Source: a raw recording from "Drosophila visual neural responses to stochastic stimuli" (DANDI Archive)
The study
The authors change ion channel expression in single cell types of the fly motion-detection circuit and ask how the timing of excitatory and inhibitory inputs sets the speed tuning of the direction-selective cells T4 (light edges) and T5 (dark edges).

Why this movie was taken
It is one of many recordings made to compare manipulated flies with genetic controls. This living female fly overexpresses the potassium channel slowpoke in Mi1, which excites T4. T4 and T5 in the optic lobe carry GCaMP6f, brighter when calcium rises; Mi1 is not the labelled cell. Left: fluorescence, fixed contrast. Right: dF/F against each pixel's 25th percentile in this clip, black -33.4% to white +450%, dim pixels damped. The clip covers the first 0-59.69 s of a longer recording: 195 frames, each averaging 4 raw frames (about 0.31 s), assuming 13 Hz; the file's header also says 3 Hz. The session included random gratings, but what was shown when is not stored. Stored frames appear motion-corrected, so black margins and jumps may be artefacts, and stripes or uniform flicker are probably stray stimulus light. Bleaching is uncorrected. Scale and orientation unknown; no structures labelled.

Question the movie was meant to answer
Does calcium in T4 and T5 cells change during the session, and if so where, when and by how much?

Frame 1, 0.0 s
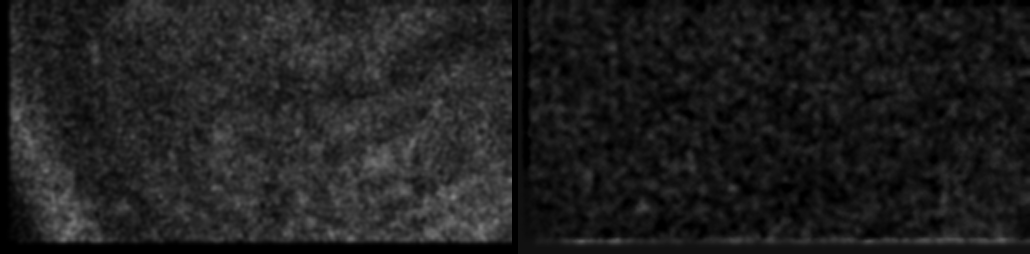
T4 and T5 neurons are near their resting calcium level as the recording opens. They are the first direction-selective cells of the fly's motion pathway. From other work, T4 dendrites in the medulla detect moving light edges, T5 dendrites in the lobula detect moving dark edges, and both send axons to the lobula plate, where four layers each represent one direction. A T4 cell compares excitation, largely cholinergic and including Mi1, with inhibition from neighbouring points in visual space, so the relative timing of these inputs sets the speeds it prefers. Here Mi1 carries extra slowpoke, a calcium-activated potassium channel that probably speeds its repolarisation and shortens its signal. Mi1 is unlabelled, so any effect must be read from T4, with T5 lying in the parallel dark-edge pathway.

GCaMP6f gives a dim, grainy baseline: a curved band of labelled neurites at one margin, separated by a darker gap from a broad, faintly streaked neuropil. These are probably different T4/T5 arbor layers, but I cannot name them. The dF/F map, including the close-up, shows only noise-like speckle near baseline and no responding terminals; the thin line along the border is a registration artefact. Either no effective motion is on screen, or responses are below the noise.

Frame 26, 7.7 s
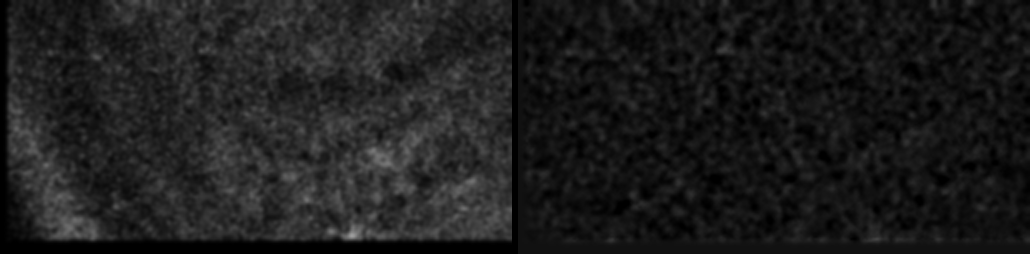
T4 and T5 stay near resting calcium through these first eight seconds: neither the curved band nor the broad neuropil shows a dF/F rise that outlasts the flicker. The brightest patch within the broad neuropil keeps its place while its dF/F stays flat, so it probably marks densely packed or strongly expressing neurites rather than active ones.

One small spot at the cut edge of the neuropil brightens on and off and is clearest in the last seconds, but its dF/F is weak and confined to the border. Slight brain movement bringing a bright neurite into view explains this better than a calcium transient, though a local response cannot be excluded.

The quiet fits direction-selective cells that lack effective motion in their receptive fields. It does not show that slowpoke in Mi1 has weakened T4, because the stimulus timing is unknown and T5, whose pathway does not rely on Mi1, appears equally silent.

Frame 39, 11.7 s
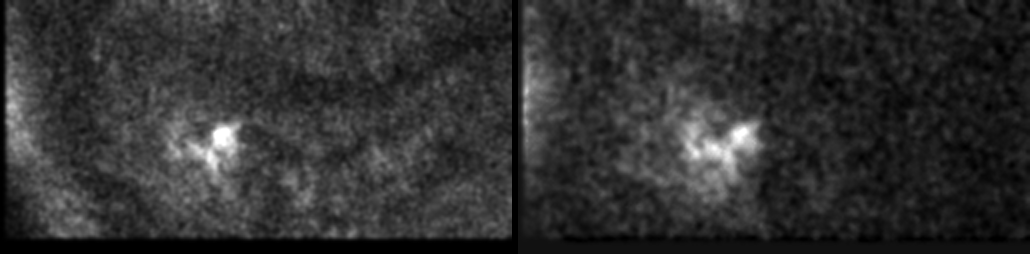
T4 or T5 neurons now give their first clear calcium responses. From about 10.5 s a small patch in the broad neuropil brightens, reaching nearly 200% dF/F at 10.8 s, with a weaker rise at the cut-edge end of the curved band. By 11.1 s a fine process in the dark gap beside the band joins it, and by 11.4 s this process has lengthened and reaches about 260% while the first patch fades. By 11.7 s both have given way to a much stronger, branched cluster in the neuropil between them, and part of the band farther along the margin has also lit up. The cluster was near baseline about 0.3 s earlier, and its core now reaches several hundred percent dF/F. The surrounding neuropil keeps its place, so sliding tissue is an unlikely cause, and stray light would be striped or uniform.

Because the tissue is retinotopic, a moving edge crossing neighbouring receptive fields could recruit separate groups of neurites in turn. The fainter halo is probably weakly active neighbours or out-of-focus signal. T4 remains excitable if it contributes here, but T4 and T5 cannot be told apart, so this says nothing about slowpoke yet.

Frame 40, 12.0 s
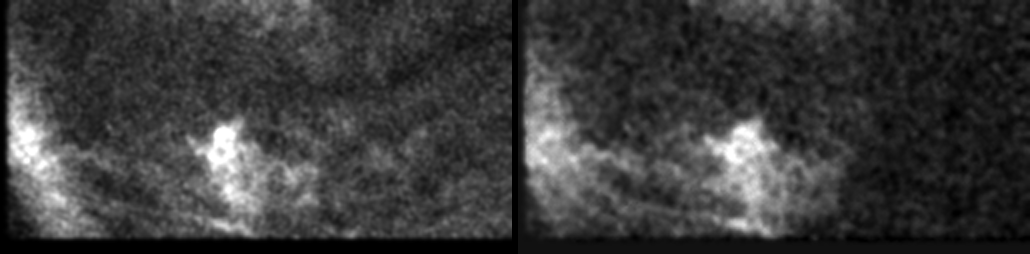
T4 or T5 neurons are now being recruited across a wider territory. In a single averaged frame, about 0.3 s, calcium climbs steeply along much of the curved band. The branched cluster's activity extends toward the cut edge of the neuropil and away from the band, while a diffuse patch at the opposite margin also brightens. The cluster's core holds its place at several hundred percent dF/F, but its arm and halo nearest the band dim, so active neurites are changing rather than tissue sliding.

This turnover fits an edge leaving some receptive fields as it enters others, although staggered onsets in cells with different tuning could look similar. Fine active processes also bridge the gap between band and neuropil, so part of the near-simultaneous activity could come from two arbors of the same cells, as when T4 dendrites in the medulla send axons to the lobula plate, but I cannot follow one process from end to end. The neuropil farthest from the band stays near baseline, which argues against a global rise or uniform stray light and suggests a spatially or directionally restricted drive.

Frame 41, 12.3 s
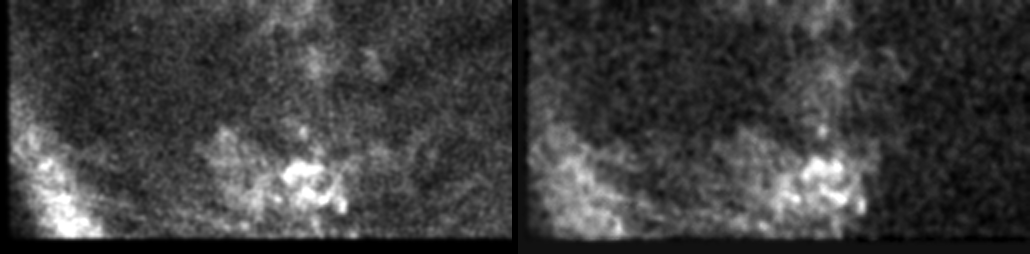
T4 or T5 activity has now passed from one group of neurites to its neighbours. Within about 0.3 s the original core falls from several hundred percent dF/F to a moderate glow, while new, compact foci light up beside it, on the side away from the curved band, in neuropil that was only weakly active before. In the band, the strongest calcium also shifts along its length toward the cut edge, and a faint column spreads inward from the opposite margin.

These shifts run in different directions and the cluster changes shape, so rigid brain movement cannot explain them. They strengthen the earlier reading of an edge sweeping across a retinotopic map: each cell responds briefly as the edge crosses its receptive field, and the old core's residual glow is probably calcium being cleared and GCaMP6f unbinding it. The compact foci may be individual terminals or dendritic tufts. The neuropil farthest from the band remains quiet. Without the stimulus speed, this progression does not reveal slowpoke's effect on T4 timing.

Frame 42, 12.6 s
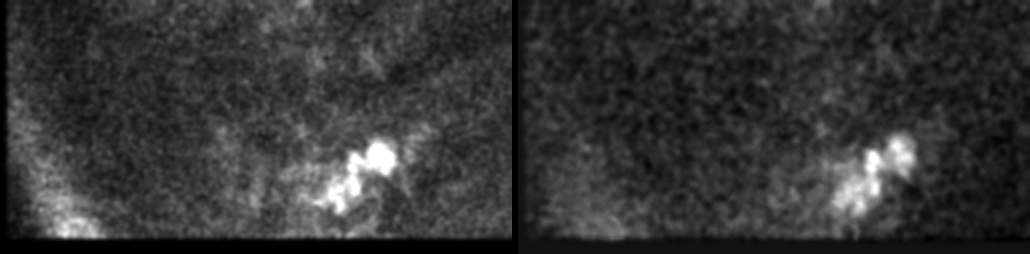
T4 or T5 activity has advanced again, into neurites still farther from the curved band, as the cells behind it go quiet. The foci that were strongest at 12.3 s have mostly fallen to a weak glow, while a chain of compact foci now peaks at several hundred percent dF/F, its far end in neuropil that was near baseline one frame earlier. This third step in the same direction strengthens the reading of an edge crossing a retinotopic map, with each group of cells active for only about one or two averaged frames.

Calcium also drops sharply along the band and in the patch at the opposite margin. The band's remaining signal is strongest at the cut edge, so its activity is probably leaving the imaged field. Its fading therefore does not count against band and neuropil being two arbors of the same cells: the stretch of band that matches the present chain may simply lie beyond the cut edge. A focus shift could add to the widespread dimming but would not readily produce the stepwise advance.

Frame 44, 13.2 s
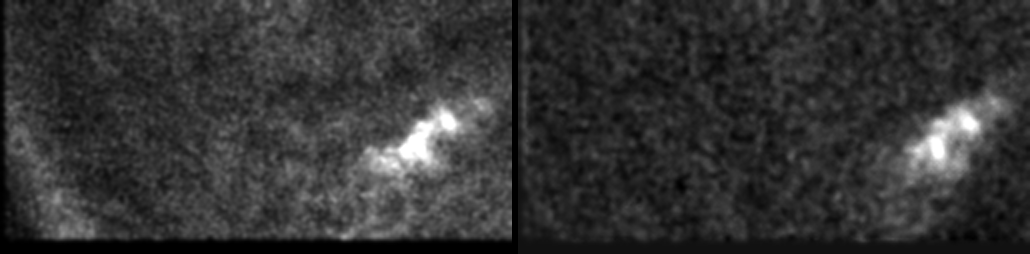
T4 or T5 activity keeps travelling away from the curved band, now into neuropil that stayed quiet throughout the earlier steps. By 12.9 s an elongated group of neurites just beyond the previous far end reaches the top of the dF/F scale, while the oldest foci fade to a weak trace. By 13.2 s that group has dropped to a moderate level, different foci peak beside and beyond it, and a fainter tip marks neurites just being recruited. The pace is similar across both steps, as expected for an edge moving steadily over a retinotopic map. The newly active region was therefore probably silent earlier because the edge had not yet reached it, not because its cells prefer another direction.

The active neurites form a narrow strip, so they may belong to one layer, though a small stimulus could also produce this. The band is back near baseline by 12.9 s while the strip stays strongly active. Since activity in the band was heading for the cut edge when it faded, the edge has probably moved on to points whose band arbors lie outside the field.

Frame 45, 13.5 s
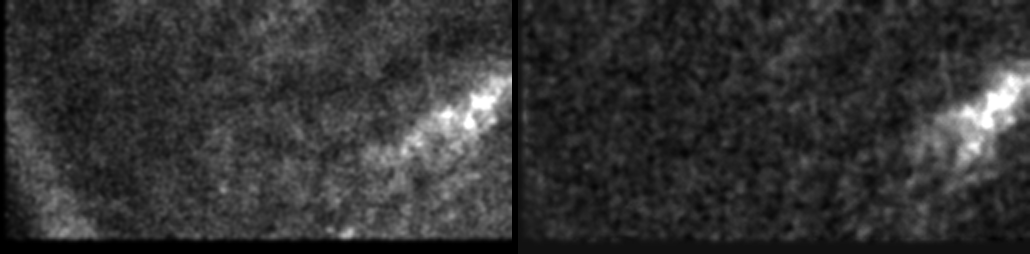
T4 or T5 activity has moved on to the far margin of the imaged neuropil, so the cells responding next may lie outside the field. Both foci that topped the dF/F scale at 13.2 s have dimmed. The one nearer the old path has fallen to a weak glow, while the faint tip just ahead has become a connected group of neurites at several hundred percent dF/F, reaching the field edge. This is another step in the same direction, as expected if an edge is still crossing the retinotopic map.

Activity fades gradually behind the front, probably because calcium clearance and GCaMP6f unbinding lag behind the end of synaptic drive. This tail therefore cannot be used to read slowpoke's effect on input timing directly.

A weaker group also brightens to one side of the strip, where there was only a faint glow before. It could be other branches of the same cells or a neighbouring layer, making the single-layer reading less secure. The curved band stays near baseline.

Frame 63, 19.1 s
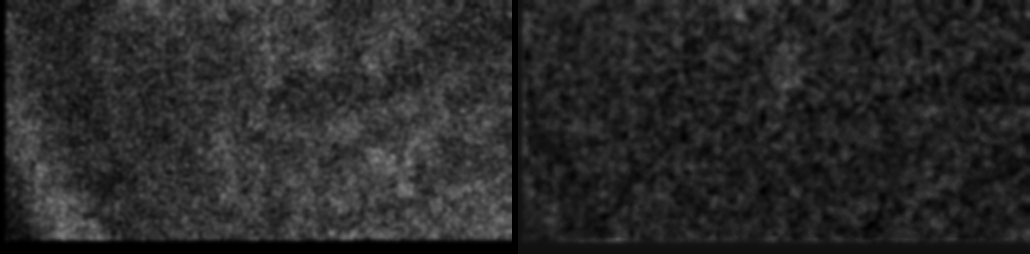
T4 or T5 neurons return almost to resting calcium once the travelling response reaches the field margin. The strip that reached several hundred percent dF/F at 13.5 s is only a trace by 14.5 s, while the surrounding neuropil keeps its place, so calcium has fallen rather than the tissue sliding away. The drive has probably ended or moved beyond the field. A fall within about a second fits calcium extrusion plus GCaMP6f unbinding, with no sign of prolonged firing. A small uniform lift remains across the field, equally large over dim and bright tissue, so it is probably stray light from a screen left brighter, as a passing bright edge would leave it, not residual calcium.

A second, weaker response appears at 14.8 s and peaks at 15.1 s at about 200% dF/F, in a narrow group of neurites running roughly parallel to the old strip but nearer the cut edge. It is faint by 16.0 s and essentially gone by 16.9 s. These may be arbors in a neighbouring layer with another preferred direction, or cells with receptive fields elsewhere; a brief focus shift is less likely but possible. From then to 19.1 s only faint, inconstant patches remain, and the curved band stays near baseline.

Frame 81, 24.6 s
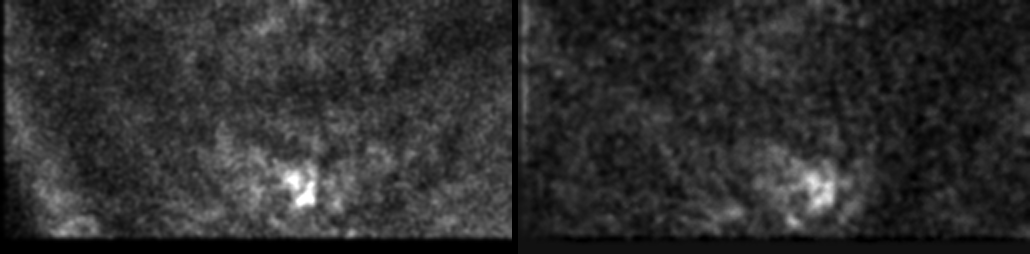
T4 or T5 neurons start a second strong bout of calcium activity after about four seconds near rest. From 19.1 to 22.8 s only faint, brief patches appear, so the first response left no sustained activity. At 23.4 s a fine process lights up at the cut edge near the curved band, and at 23.7 s a small ring of neurites follows in the dark gap beside the band, with a faint trail toward the cut edge. The gap therefore contains labelled processes, dim at rest. The ring could be arbor branches around an unlabelled core or cytoplasm around a nucleus; I cannot tell which.

Activity then travels. At 24.0 s a diffuse patch brightens just inside the neuropil as the ring dims, at 24.3 s a compact cluster farther from the band nears 400% dF/F while the opposite margin also brightens, and by 24.6 s the peak has stepped to a branched cluster near the cut edge, where calcium was at baseline 0.9 s earlier. This is another sweep away from the band, as expected if a second edge crosses the retinotopic map in the same direction. The band itself responds little, so this edge probably differs from the first in position or in contrast, bright or dark. Renewed strong responses show that these cells recovered, but not how slowpoke affects T4.

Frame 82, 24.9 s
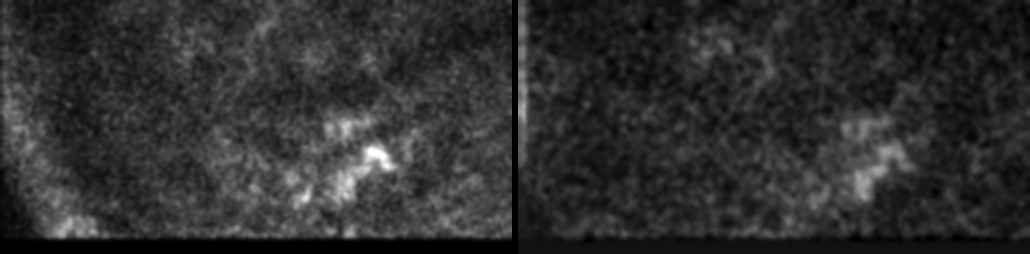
T4 or T5 activity has stepped to new neurites farther from the curved band, as an edge crossing the retinotopic map would produce. In about 0.3 s the branched cluster falls from several hundred percent dF/F to a weak residue. Beside it, neuropil that was near or only slightly above baseline lights up as an elongated, branching group, at roughly 200-300%. The band keeps its place and the new group has a different shape, so the cluster has not simply slid sideways. After the ring and the cluster, this third position strengthens the sweep reading for the second bout.

A fainter, separate group appears farther from the cut edge. It could be cells with neighbouring receptive fields or arbors in another layer. The lower dF/F may reflect weaker drive, but an edge reaching these cells partway through the averaged frame would look similar. The patch at the opposite margin stays weakly active, and the band itself shows little response.

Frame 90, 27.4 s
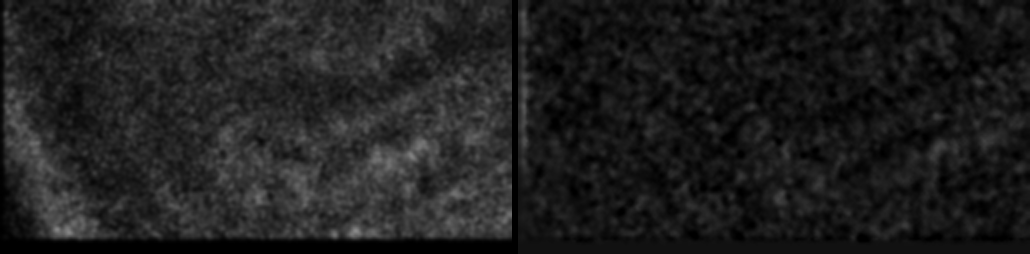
T4 or T5 neurons complete a second travelling response and return close to resting calcium. At 25.2 s activity spreads from the elongated group into a broad, branching patch farther from the curved band, with bright foci at several hundred percent dF/F by 25.5 s. By 25.8 s most of that patch has faded, while weaker activity occupies neuropil near the far margin. Only a trace remains at 26.2 s, and almost nothing after 26.5 s.

This response advances away from the band and ends near the same margin as the first, supporting another edge crossing the retinotopic map in the same direction. The broader patch could mean a larger stimulus, or arbors in more than one layer. The local decline is probably calcium clearance and GCaMP6f unbinding once drive ends or leaves the field. The uniform lift that had lasted since the first bout now also disappears, equally over dim and bright tissue, so the screen has probably darkened again. That suggests a bright edge in the first bout and a dark edge in this one. If so, the band, strongly active only in the first, may hold T4 arbors, while T5 carries this response; this is a guess. The faint glow at 27.4 s is too weak to call a new response, and slowpoke's effect on T4 is still not isolated.

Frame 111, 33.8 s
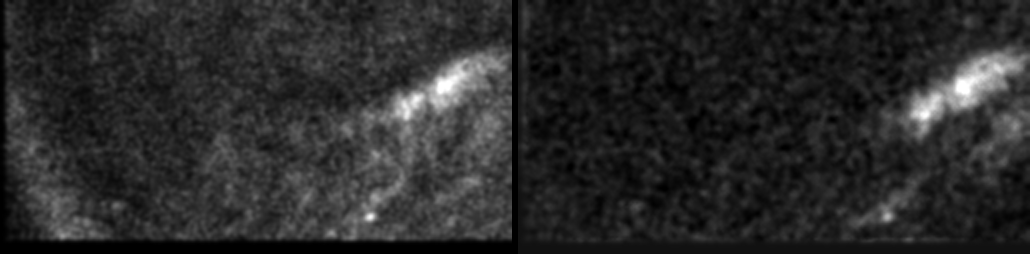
T4 or T5 neurons begin a third strong calcium response after about five seconds near rest, again leaving no sustained activity between bouts. A faint rise at 32.6 s, in the corner farthest from the curved band near the cut edge, may be its first sign. At 33.2 s a focus lights up at the far margin, by 33.5 s it has become a bright group at several hundred percent dF/F, and by 33.8 s a long, continuous strip of neurites runs from the margin along the edge of the broad neuropil, its peak already nearer the band. Activity is therefore entering from the margin where the earlier two bouts ended, which suggests motion in the opposite direction.

The strip follows the neuropil's own streaks and lies beside the first bout's path, displaced away from the cut edge, so it is probably a neighbouring arbor layer in which cells with another preferred direction are active together.

A fine process ending in a bright focus near the cut edge is also active. It seems to run toward the strip, so it may be a neurite of the same cells, but I cannot trace it throughout. The curved band stays near baseline.

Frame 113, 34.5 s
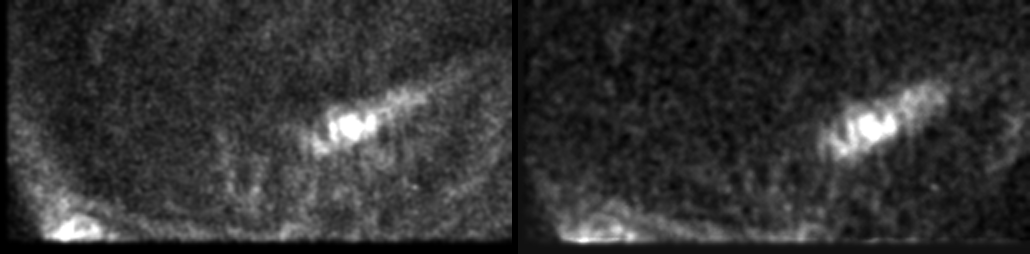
T4 or T5 neurons now carry the third response from the far margin toward the curved band, opposite to the first two bouts. Calcium peaks successively along one narrow strip: by 34.2 s neurites on the band side, near baseline at 33.8 s, reach the top of the dF/F scale, while those at the margin fade. By 34.5 s the front has advanced again and the margin end is nearly at rest. The bright focus near the cut edge stays put between the first two frames as the strip's peak moves, so this is sequential recruitment rather than sliding tissue. Reversed motion probably drives cells with the opposite preferred direction, perhaps in another layer.

That focus and its fine process fade as the strip peaks, weakening the idea that they belong to the same cells.

The band's cut-edge end starts to brighten at 34.2 s and exceeds 300% dF/F at its brightest by 34.5 s, with fine active processes leading from it along the cut edge. The resting tissue stays in register, so calcium is probably rising in the band, rather than bright tissue shifting into view.

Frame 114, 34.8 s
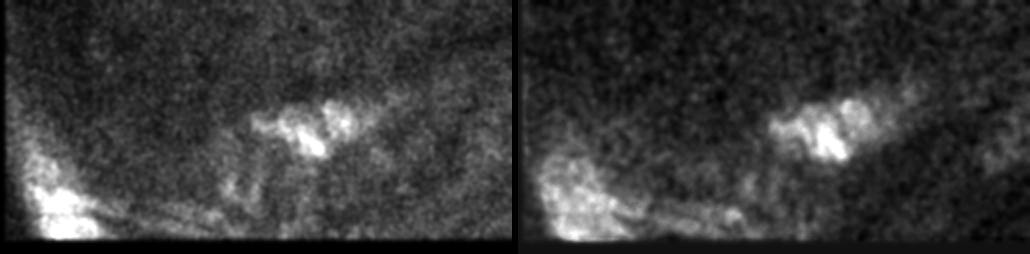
T4 or T5 activity takes another step along the strip toward the curved band, at roughly the same pace. Neurites on the band side that were weak at 34.5 s now reach the top of the dF/F scale, while the previous peak falls to a moderate glow and the far-margin arm fades further. Faint foci between strip and band stay nearly in place, so a small tissue shift cannot produce this advance. It supports an edge still crossing the retinotopic map in the reverse direction.

The band's end near the cut edge now brightens over a broad area well inside the tissue, nearing 400% dF/F, with weaker signal along fine processes that run from it toward the neuropil. The tissue stays in register, so calcium is rising in the band as well. The strip's front has not reached the band, so these may be different cells, or dendrites and terminals of the same cells in two layers; single processes cannot be followed from end to end.

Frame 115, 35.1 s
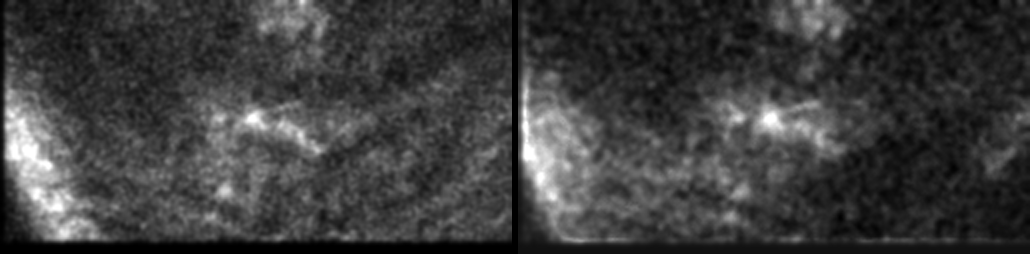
T4 or T5 activity reaches its next position toward the curved band, while calcium also moves along the band itself. In the strip, the foci that peaked at 34.8 s dim to a thin, weaker line. The band-side tip, moderate a frame ago, is now the brightest focus, and weaker neurites are recruited just beyond it. In the band, the cut-edge end and its fine processes dim as the stretch farther from that edge brightens. The thin line along the border is a registration artefact, but the rise extends well inside it.

During the first bout, activity ran away from the band in the neuropil and toward the cut edge in the band. Both directions are now reversed, and the middle of the band again lights together with the same part of the neuropil as at 12.0 s. That pairing is expected if an edge crosses two arbor groups mapping the same visual space in the same order, as T4 dendrites and terminals would. A diffuse patch at the margin opposite the cut edge also lights up again, as it did at 12.0 s. These arbors may share a region of visual space, whether or not they belong to the same cells.

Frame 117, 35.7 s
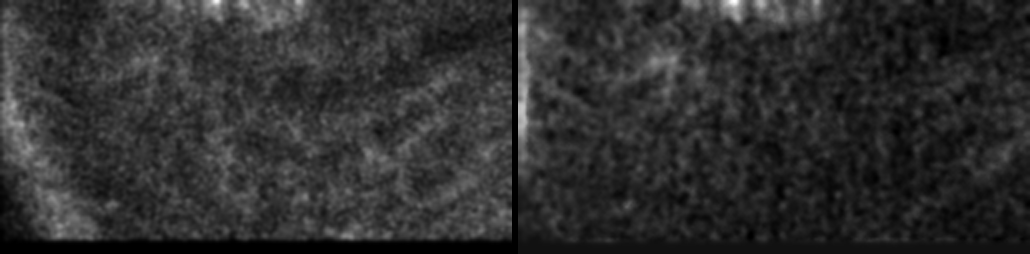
The third T4 or T5 response is now fading as it nears the curved band. By 35.4 s the compact foci of the strip have dropped to a trace, and a broader, much weaker patch of neurites is active beyond them; by 35.7 s only a small glow remains, one step nearer the band. The direction holds while the amplitude falls, probably because the edge is reaching the end of the visual space these arbors map, or because the remaining neurites lie partly out of focus.

In the band, calcium moves farther from the cut edge at 35.4 s, then falls almost to rest; the bright line left at the border is probably a registration artefact.

Neurites at the margin opposite the cut edge stay active, and by 35.7 s they hold the strongest signal, with a new focus on the band side. A small tissue shift may add to this, but the band barely moves, so this group is probably being swept in the same direction, slightly later.

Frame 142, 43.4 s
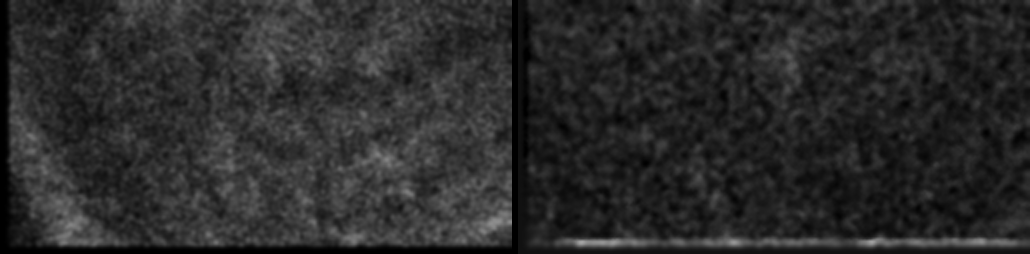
T4 or T5 neurons finish the third response and settle back to resting calcium. Between 35.7 and 36.3 s the strongest neurites at the margin opposite the cut edge still shift toward the curved band, and at 36.0 s a process in the gap lights up beyond them, so this group was probably being swept in the same direction, although the last steps are small. It keeps only a weak trace by 36.9 s and is near baseline by 38.2 s. This fall within one to two seconds resembles the earlier bouts and fits calcium clearance and GCaMP6f unbinding once drive ends.

The cells then stay quiet through 43.4 s, much as they did between earlier bouts. A small uniform lift persists, as after the first bout; it is equally large over dim and bright tissue, so it is probably light from a screen left bright, not calcium. One small spot midway along the neuropil, near the same margin, glows faintly on and off, clearest at 42.8 s. It may be weak activity in a few neurites or a process drifting through focus. The bright line along the cut edge is a registration artefact. Without stimulus timing this silence says nothing about slowpoke in Mi1.

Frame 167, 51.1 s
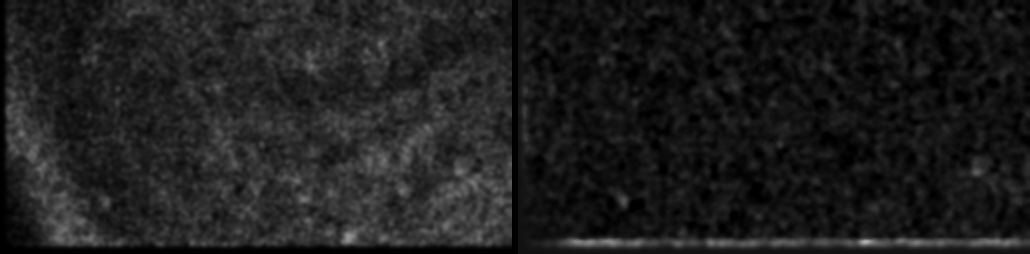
T4 or T5 neurons produce a fourth calcium response, sweeping toward the curved band, and return to rest. After roughly eight quiet seconds, calcium rises at the far margin at 45.5 s and forms an arc of neurites there by 45.8 s. From 46.2 to 47.7 s the peak then steps along a narrow strip, at every averaged frame nearer the band. The path closely follows the third bout's strip, so the same layer is probably reused by another edge moving in that direction. Peaks of roughly 250-350% are lower than in the third bout, and the activity broadens as it nears the band. A focus at the cut edge, faint at rest, reaches the top of the dF/F scale at 46.2-46.5 s and fades by 47.1 s, and neurites at the opposite margin respond at 47.4-47.7 s.

The band stays near baseline, unlike in the third bout. The uniform light lift that had persisted since that bout also disappears, so this was probably a dark edge following a bright one. A silent band would fit T4 arbors that ignore dark edges while T5 responds, though this is a guess.

By 48.6 s only traces remain, including a fine process near the band. The few isolated foci between 48.9 and 51.1 s are too small to call a new response.

